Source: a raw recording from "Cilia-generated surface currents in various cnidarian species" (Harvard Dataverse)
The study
Live cnidarians of many groups, including corals, anemones, octocorals, hydrozoans and jellyfish, were filmed after a concentrated suspension of fluorescent beads was applied, to trace any water movement along the body surface. There are usually three specimens or colonies per species; no treatments or controls are recorded.

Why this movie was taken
It is one recording of this survey, showing live Stylaster roseus colony #2, a lace coral (a branching calcified hydrozoan colony). Beads are 63-75 µm and appear as bright dots, clumps or clouds, or as discs when out of focus; glow makes them look larger than they are. Cilia are not labelled and no tissue stain is recorded; tissue and background tints depend on the lighting. Single-view magnified colour-camera video under red fluorescence lighting; the round black border is the edge of the optics. 315 frames, 0.1001 s apart, 0.0 to 31.4 s of a 32 s video (one frame in 3 kept, shrunk 4.50x, dark margins cropped), taking 29.97 frames/s as real time. Scale, orientation and time of bead application are not recorded. Sinking, leftover flow, animal movement and mucus can also affect beads; whole-view shifts and focus or brightness changes can come from the camera or operator.

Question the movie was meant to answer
Do beads move along the colony surface, and if so, where, in which direction and how steadily?

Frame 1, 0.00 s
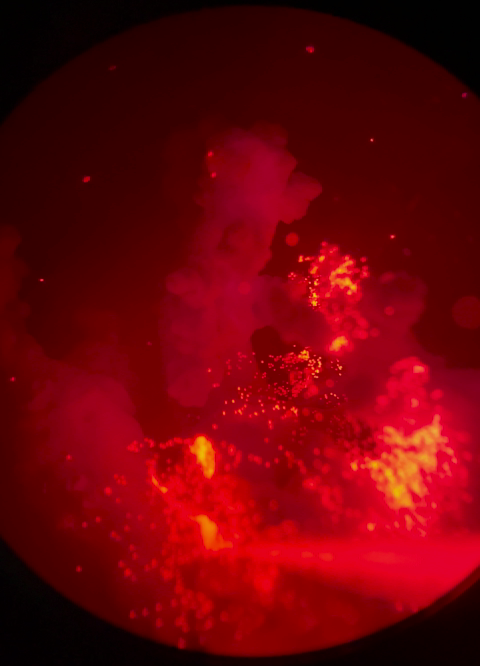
The living system is a lace coral colony: a branching calcium carbonate skeleton covered by thin living tissue, with the coenosarc, a network of canals, linking many small polyps. In Stylaster, each feeding gastrozooid sits in a pore ringed by slender dactylozooids, which probably defend it and help catch prey; the whole ring is called a cyclosystem, and is documented in this species [PMC3142106]. Many cnidarians also carry ciliated surface cells whose coordinated beating can move water and mucus, helping with cleaning, feeding or gas exchange. Whether this hydrozoan's outer tissue does so is the question: beads carried repeatedly along a branch in a consistent direction would suggest surface transport, with cilia one possible driver, while beads that stay put or simply sink would give no sign of it.

At the start, the colony already carries a heavy, patchy bead load. The knobbly upright branch is nearly bare, with only a few beads near its tip, whereas dense clumps lie on or just above the side branch and the lower branches, and scattered beads surround them. Clumping could reflect mucus, bead stickiness or uneven delivery. The blurred bar near the base is probably a delivery tool, so leftover flow is possible. Individual polyps cannot be resolved, and one frame cannot show whether any bead is moving.

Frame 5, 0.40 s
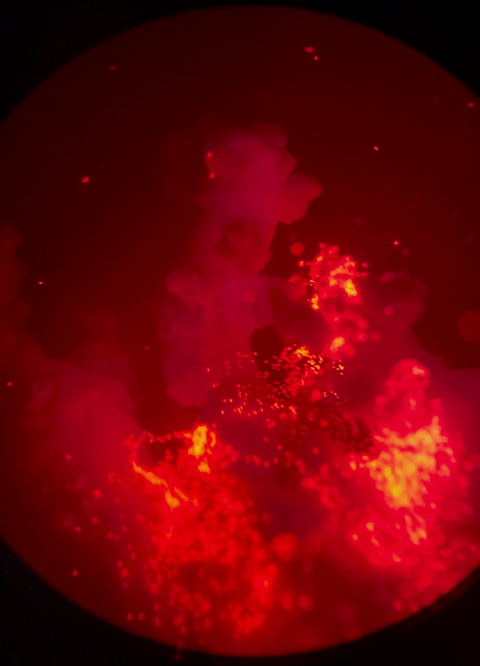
The colony shows no transport of its own yet; the water around it is still being stirred by bead delivery. The tapered tool pulls away from the base within these 0.4 s, confirming the earlier suspicion and uncovering beads beneath it that need not be new arrivals. Beside the lower left branch, the cloud spreads, and a compact clump is drawn out into an oblique strand. Mucus could hold such a strand together, but shear from the delivery jet could also stretch a dense bead suspension.

Beads in open water drift differently by place: those beside the side branch move outward and downward, while several near the left base move away from the plume. That speed and divergence fit leftover flow, perhaps with sinking, better than coordinated ciliary beating. Meanwhile, the two beads near the upright branch's tip and the large clumps on the side and lower right branches barely shift, so they are probably resting on, or stuck to, the coenosarc.

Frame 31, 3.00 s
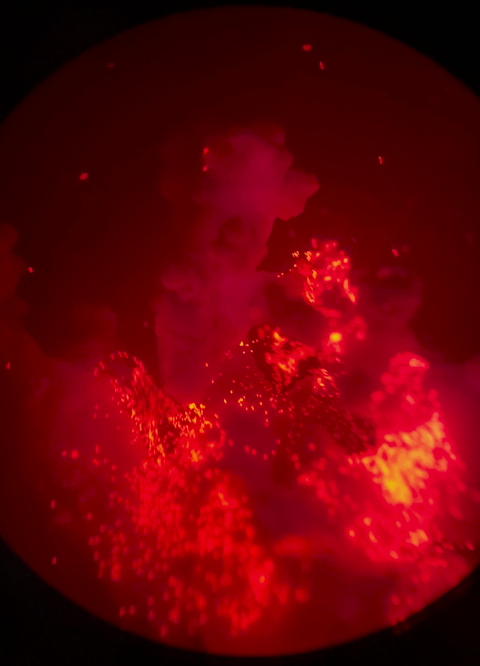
The water around the colony is still moving in bulk, and no transport by its tissue can be separated from that. Two free beads right of the upright branch drift down and outward until about 2.6 s, then quickly reverse by 3.0 s. At about the same time, beads along the lower left branch stream up and outward as short streaks. Cilia would be expected to drive steadier flow close to the surface, so such a sudden, far-reaching change points to a pulse of water, perhaps from handling.

The oblique strand and its neighbouring clump fray into separate beads, so any mucus binding them was weak; a dense suspension being sheared apart is likelier. The side-branch clump also changes shape and sheds beads at its edge, so the earlier note made it sound too firmly held. The lower right mass and the pair near the upright tip stay with their branches, probably in sheltered water or stuck to the coenosarc.

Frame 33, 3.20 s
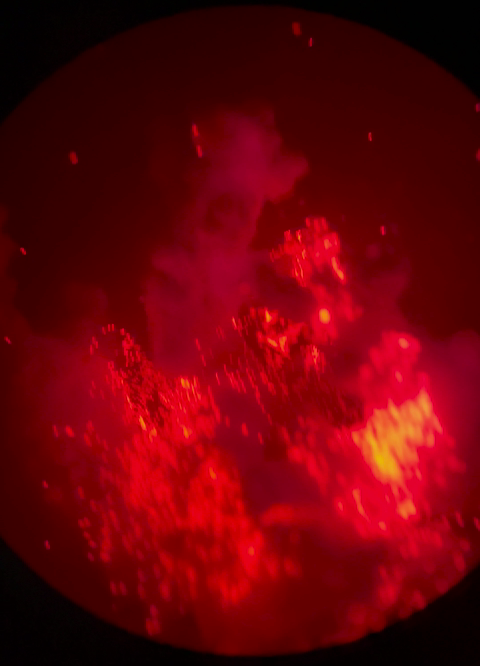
The colony still gives no sign of moving water itself; the large displacement here is almost entirely a shift of the whole specimen relative to the camera. Until 3.10 s the branches hold still, and then by 3.20 s the upright branch, the heavy bead masses and most beads in open water all jump the same way, smearing into parallel streaks even where beads seem to be resting on tissue. Ciliary beating moves water along a surface and could not carry a rigid calcified skeleton with it, so handling of the dish or camera is the likely cause.

Before the jump, beads along the lower left branch lose most of their streaking by 3.10 s, so their earlier surge was brief, which fits a water pulse better than sustained ciliary flow. The two free beads right of the upright branch rise slightly before the colony shifts, but end almost where they began relative to it, so their reversal was probably part of the same disturbance. The pair near the upright tip keeps its place on the branch.

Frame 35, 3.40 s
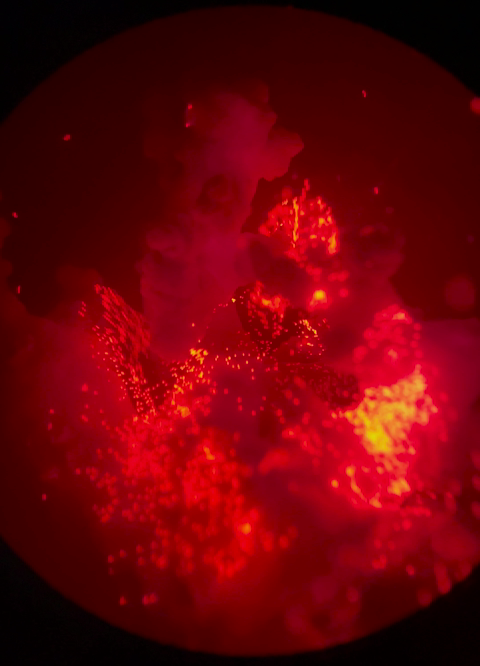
The colony is again displaced as one piece by handling, and the lower left branch now offers the first localised bead motion worth following. The branches and their bead loads shift together by 3.40 s. Focus also sharpens, so the finer points across the central branches are beads better resolved, not new arrivals.

Near the outer end of the lower left branch, beads form parallel streaks slanting along it, while those at its base and on the central branches are compact dots. Whole-view shake should have smeared them all, so water is probably moving past this branch. My last note called its surge brief too soon: it has resumed or never fully stopped. Surface cilia could contribute, but leftover flow or a wake from the jolt is likelier, since free beads right of the upright branch also rise relative to it, although depth differences could exaggerate that. One streaked frame cannot give direction or steadiness.

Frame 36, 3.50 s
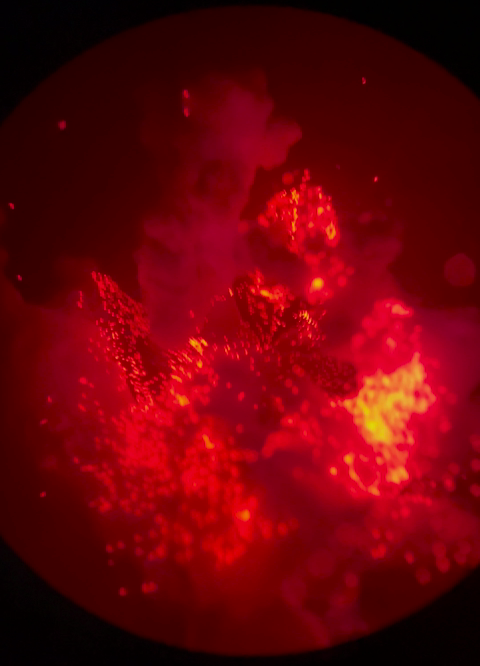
The colony shows no transport of its own here, because handling again moves it as a unit. Between 3.40 and 3.50 s the upright branch, the bead-laden branches and the free beads right of the upright branch all shift upward by nearly the same amount. Those free beads therefore no longer rise appreciably relative to the coral, which suggests that the earlier disturbance was fading there. A few free beads at the far left lag slightly, which could be residual flow or a difference in depth.

Beads on the lower left branch keep their overall arrangement and move with it, while beads on the central branches, compact before, are now drawn into short slanting streaks. That weakens my last note's case for localised flow at the lower left branch: streaking appears in different places from frame to frame, as jolting or brief eddies could produce. The large lower right mass keeps its outline, so it is probably resting on or adhering to the coenosarc.

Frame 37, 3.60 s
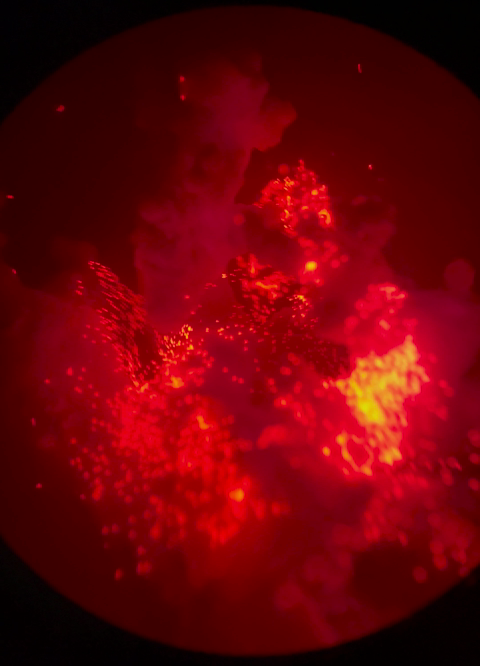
The whole colony is still being displaced by handling, and its tissue shows no transport that can be separated from that motion. The upright branch, the bead clumps and the lower right mass all shift upward and slightly sideways together, and this mass keeps its ring-shaped lower edge, so its beads are probably resting on or stuck to the coenosarc. Several free beads right of the upright branch and at the far left rise less than the coral, probably because the water lags behind the moving specimen or because these beads lie at another depth.

On the lower left branch the beads again stretch into long slanting streaks, while many on the central branches return to dots or short dashes. My last note therefore discounted this site too readily: streaking recurs here and could mark local water motion. Yet the bead patch makes no clear advance outward along the branch, so brief wake flow or uneven shake remains likelier than steady ciliary beating.

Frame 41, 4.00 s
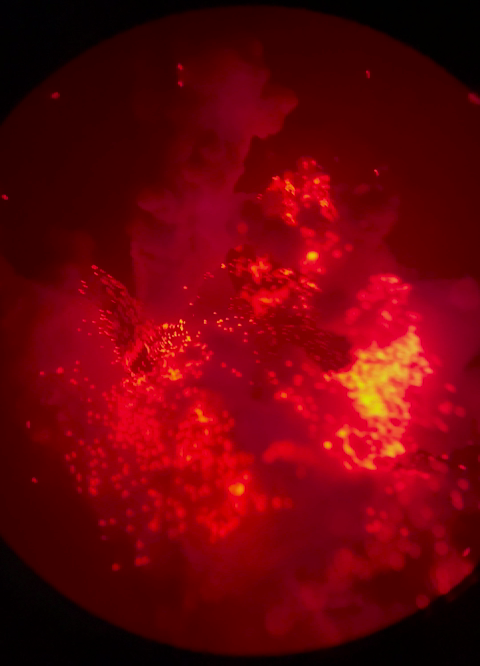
The colony still shows no separable tissue-driven transport; handling jolts it as a unit, while the surrounding water and suspended beads follow imperfectly. The branches dip, rise, dip and rise again between 3.60 and 4.00 s, ending higher. Bead streaks change with each jolt, turning nearly vertical across the central branches at 3.80 s and more oblique or sideways afterward. Steady ciliary beating should not reorient so quickly over such a wide area.

Relative to the upright branch, the two free beads to its right end up lower and farther outward. The outer end of the lower left bead patch also drops back relative to the coral, most clearly by 3.90 s. Water lag, sinking or depth differences could explain both shifts. This gives no support for outward transport along that branch, and suggests its streaking beads are at least partly suspended. The pair near the upright tip and the ring-edged lower right mass stay with their branches, consistent with beads resting on or stuck to the coenosarc.

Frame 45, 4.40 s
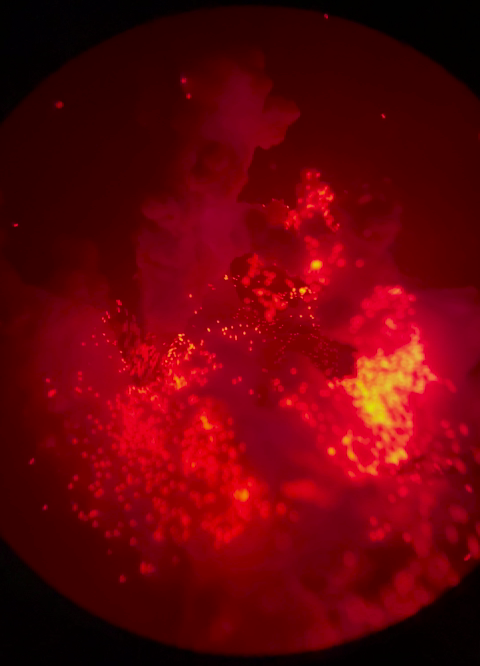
Water and loose beads around the colony lurch relative to the coral, which is hard to attribute to cilia. From 4.00 to 4.30 s the branches mostly jitter down and back as a unit, as handling would make them do. By 4.40 s many beads drop much farther than the branches do: the free bead right of the upright branch, one at the far left, the outer end of the lower left bead patch and the soft-edged strip beside the lower right mass.

The lower left patch thus draws inward and downward, opposite to its earlier outward surge, strengthening the case that many of its beads are suspended. Beads at several depths and on both sides move almost together within 0.1 s, fitting a water pulse better than sinking or steady ciliary beating. The side-branch clump also narrows, so part of it is loose. The lower right ring and, approximately, the pair near the upright tip stay with the coral, probably sheltered or adhering to tissue.

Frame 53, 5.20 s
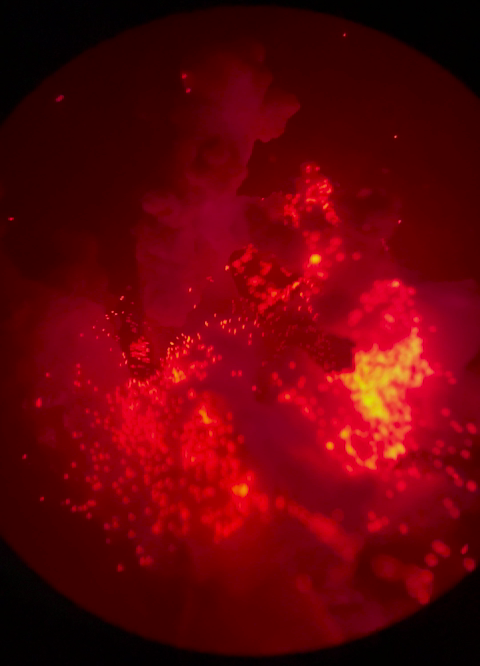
The water around the colony is sloshing back and forth, with no separable sign that the coenosarc is driving flow. The upright branch stays nearly in place while the free bead to its right drops by 4.50 s, returns by 4.80-4.90 s, and then drops again and moves outward by 5.20 s. The outer end of the lower left bead patch rises and falls almost in step, showing that the water pulse I described earlier was part of an oscillation. Coordinated cilia usually drive sustained, directed flow near tissue, so these reversals over several tenths of a second fit handling better.

Below the lower right mass, a blurred clump stretches, shortens and stretches again. Elastic mucus could recoil like this, but the matching movement of free beads makes water motion sufficient. The mass's ring-shaped edge and the pair near the upright tip remain with the coral, so they are probably sheltered or adhering. Slower ciliary transport could still be hidden beneath the slosh.

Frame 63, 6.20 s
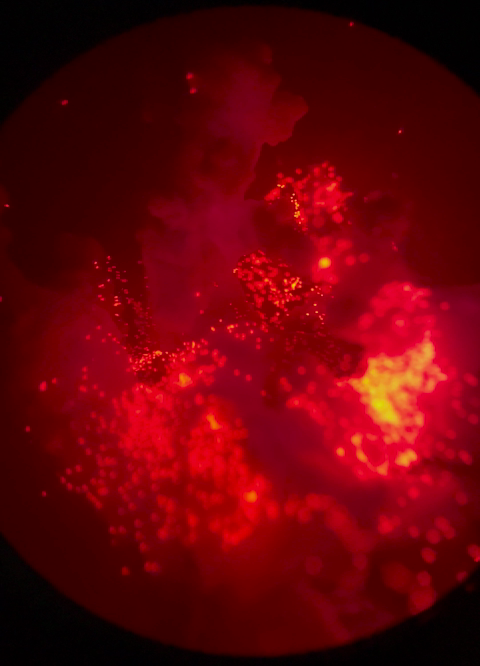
The water around the coral is still sloshing, and one more cycle leaves no clear net transport that could be credited to cilia. Relative to the upright branch, the free bead to its right rises by 5.50 s, sinks past its starting level by 5.90 s and rises again by 6.20 s. The outer end of the lower left bead patch extends, draws inward and extends again in step, returning close to its 5.50 s reach. A repeat of roughly 0.7 s, shared by beads far apart, fits water rocking after handling. Individual cilia beat much faster, and together they would normally drive one-way flow.

The blurred strand below the lower right mass bends when those beads rise and lengthens when they fall, so passive flexing in the slosh explains it better than elastic recoil. It stays coherent, though, so some mucus binding is possible. On the side branch, beads along the inner edge repeatedly spread out, so part of that load is loose. The ring-edged mass and the upright-tip pair remain with the coral, probably sheltered or adhering.

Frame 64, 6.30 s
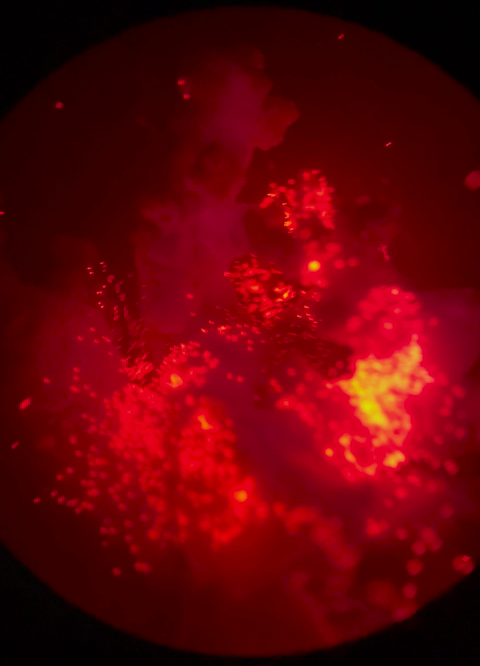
The whole colony is knocked sideways again, and the water around it begins another downward swing; neither motion points to transport by the coenosarc. The upright branch, the side branch and the lower right mass shift together within 0.1 s. Beads on the central branches are drawn into short streaks, as the moving specimen would do to beads resting on it.

Free beads right of the upright branch and several beside the lower left branch fall well beyond the colony's own shift, and their streaks slant differently from those on the central branches. Coming straight after the rise seen at 6.20 s, this drop fits the rocking cycle already described, too fast and widespread for sinking or steady ciliary flow. One bead at the upper far left stays within a short distance of its place relative to the coral, so it is probably stuck to something and not a tracer of the water. The ring-edged mass and the upright-tip pair keep their places on the coral, consistent with shelter or adhesion.

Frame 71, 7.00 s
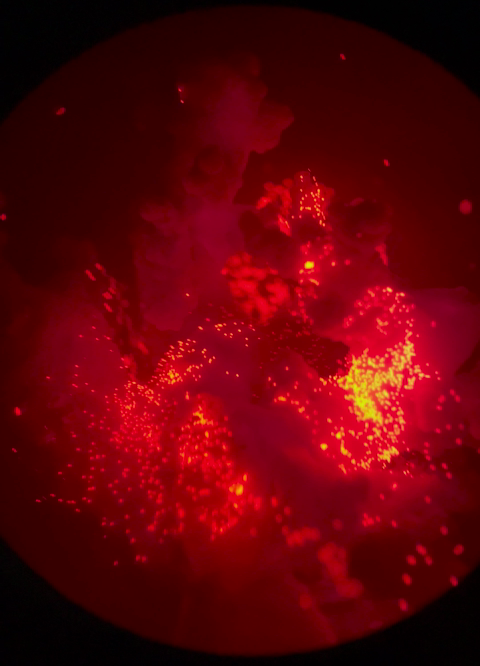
The coral still shows no transport of its own, and the water around it keeps rocking. The free beads right of the upright branch fall until about 6.60 s, rise by 6.80 s and sink again by 7.00 s, while the branches end close to where they started. That is a quicker, less regular reversal than the roughly 0.7 s cycle I described, as would be expected if fresh jolts, such as the colony's sideways lurch at 6.60 s, keep re-exciting the slosh. The upper far-left bead again takes little part in the swing, as expected if it is stuck.

Refocusing resolves the lower right mass into separate beads, so it is a crowded deposit rather than one solid clump; thin mucus between the beads remains possible. Its ring-shaped edge stays put over this interval, consistent with beads settled on or stuck to the coenosarc. Below it, the blurred strand now appears as two pieces, probably pulled apart by the slosh, though sharper focus could have exposed an existing gap. This weakens the case for strong mucus binding.

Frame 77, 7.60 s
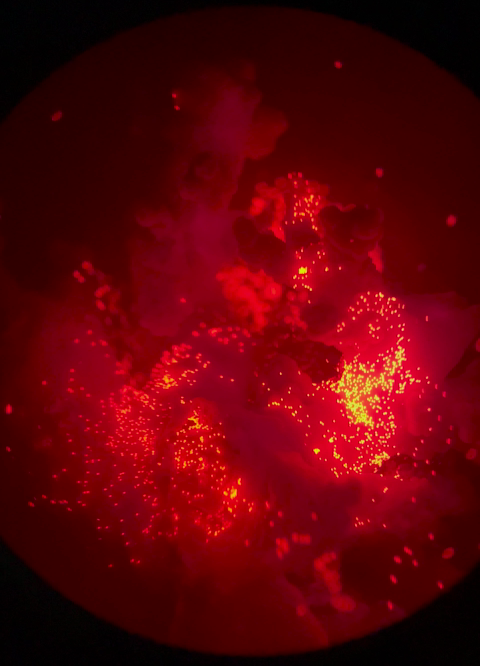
The water around the coral completes another rocking cycle, leaving no clear net transport to credit to cilia. Relative to the upright branch, the free bead to its right sinks and moves outward until about 7.20-7.30 s, then returns almost to its starting position by 7.50-7.60 s. Beads below the lower right mass swing down and back nearly in step. This reversal resembles the earlier cycle of roughly 0.7 s and fits passive slosh rather than the one-way flow expected of coordinated ciliary beating.

The two pieces of the blurred strand close up as it swings down, look nearly continuous at 7.40 s, then separate again. My last note was too quick to suggest a break: they could be loosely tethered by mucus, or merely shifting together in the flow. Sharper focus shows individual beads keeping their arrangement in the ring-edged mass, consistent with settling or adhesion. Nothing creeps visibly along that surface, though slow ciliary transport could escape notice over 0.6 s.

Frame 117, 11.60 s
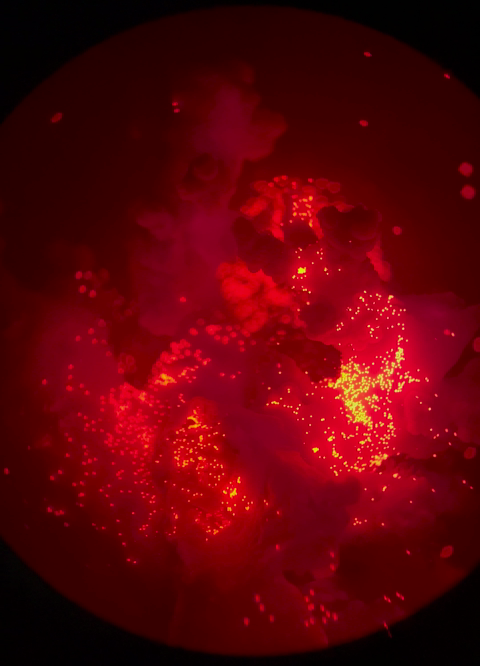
With the jolts over, the colony surface begins to show slow, directed bead transport. On the lower right mass, beads below its dense core creep down toward the outer rim by about one bead width in 4 s, while beads above the core edge toward the inner rim, beside a dark lobe. On the lower left branch, upper beads creep toward the notch beside the upright branch and outer ones away from the colony. The core and the base deposit barely move, so a shift of the whole specimen cannot explain this. Cilia or a sliding mucus sheet could carry the beads; so could gravity if these surfaces slope.

The two free beads right of the upright branch descend several times faster and drift outward, while a new bead follows from above. Beads below the lower right mass also descend, but shift slightly inward. All this probably combines sinking with weak residual flow. The water still rocks, about one and a half times per second. The blurred strand falls out of view piece by piece, its neighbours looking like separate beads as they sharpen, so strong mucus binding is unlikely.

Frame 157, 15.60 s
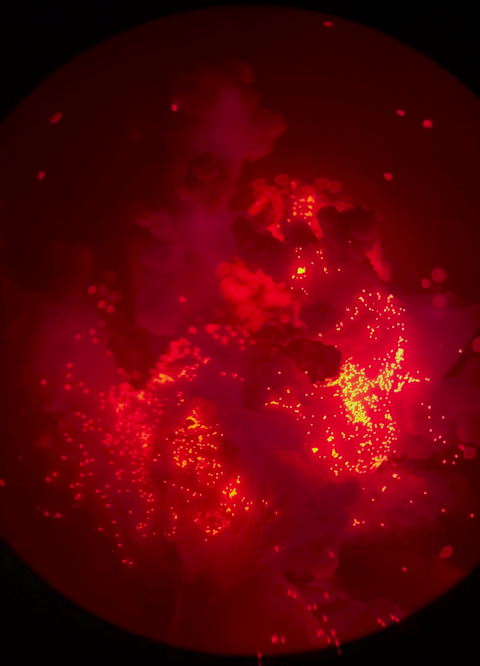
The colony surface keeps carrying beads slowly and steadily, and the paths are now clear. On the lower right mass, beads between the core and a dark lobe creep inward to the rim at roughly a third of a bead width per second, and those below the core creep down to the outer rim at about a quarter. On the lower left branch one group heads for the notch beside the upright branch, opposite to the descent of loose beads, and another spreads outward. Neighbouring core and base beads stay almost still, so the motion is local. Taking a bead as about 70 µm, these speeds are only some 15-25 µm/s, far below the roughly 300 µm/s measured near ciliated black coral surfaces [PMC13319206]; ciliary drive, mucus slip and sliding down slopes all remain possible.

The open water still rocks about 1.5 times per second by roughly two bead widths, but creeping beads take no visible part, so they are probably held against tissue or mucus. Right of the colony, sharp beads descend outward while a blurred pair falls nearly twice as fast and inward, which suggests weak circulation varying with depth. Another bead enters from the far left and drifts inward. The upright-tip pair now overlaps, the upper bead having crept down to the lower.

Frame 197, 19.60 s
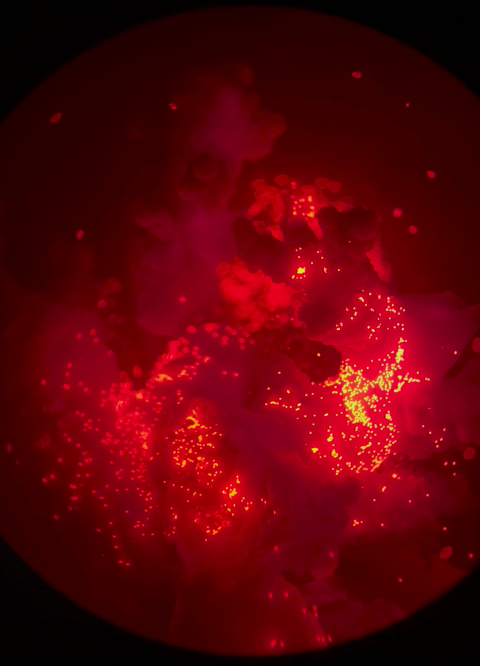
Slow, directed carriage along the coral surface continues, while the water around it circulates weakly and loose beads descend. Beads above the core of the lower right mass keep converging on its inner rim, now about a third slower than in the previous 4 s, and beads below it keep heading for the outer rim. The lower left branch still moves beads toward its notch and outward. The core and base deposit remain fixed, which argues against drift of the view and makes stretching of the whole tissue unlikely. The paths fan away from still zones toward branch margins, as a cleaning surface would do, but beads sliding off convex ground would fan out too.

Right of the upright branch, two beads descend while moving outward, but a slightly broader bead beside them falls about 1.5 times as fast while moving inward. A small, sharp bead entering above also drifts inward, so focus does not sort the two directions as neatly as my last note suggested. These beads sway with the continuing rocking of the water, so the mean circulation is superimposed on a weakening slosh. At the far left, another bead descends toward the colony. Residual circulation, perhaps with convection, could cause the open-water paths, and none follows a branch surface.

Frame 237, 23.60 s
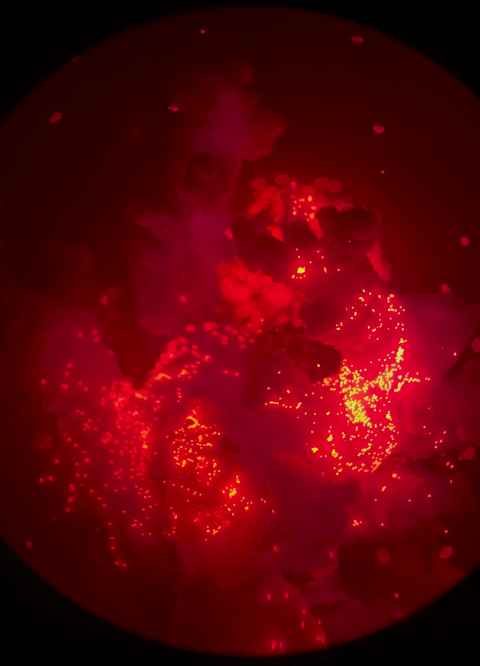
The colony continues to shift beads along its surface in the same directions, but more slowly in places. Beads below the core of the lower right mass now creep toward the outer rim at roughly half their pace of several seconds ago, while the inner-rim group and the lower left branch have slowed less. The rims are thinning as beads reach them, whereas the core keeps its beads, so the deposit is being cleared from its edges. Steady ciliary beating should hold its speed on unchanged ground; a decline would suit mucus slowing, beads catching on tissue or gentler slopes, though none of these is shown.

Right of the upright branch, three beads descend while drifting outward, whereas the small sharp bead sinks at a similar rate but drifts inward. Similar descent with opposite sideways drift suggests settling plus gentle, depth-varying circulation. The broader bead crosses the side branch's outer edge while keeping its downward, inward course; it is visible over the branch, so it probably passes in front, too far away to feel any thin surface flow. At the far left, another bead sinks inward, again following no branch.

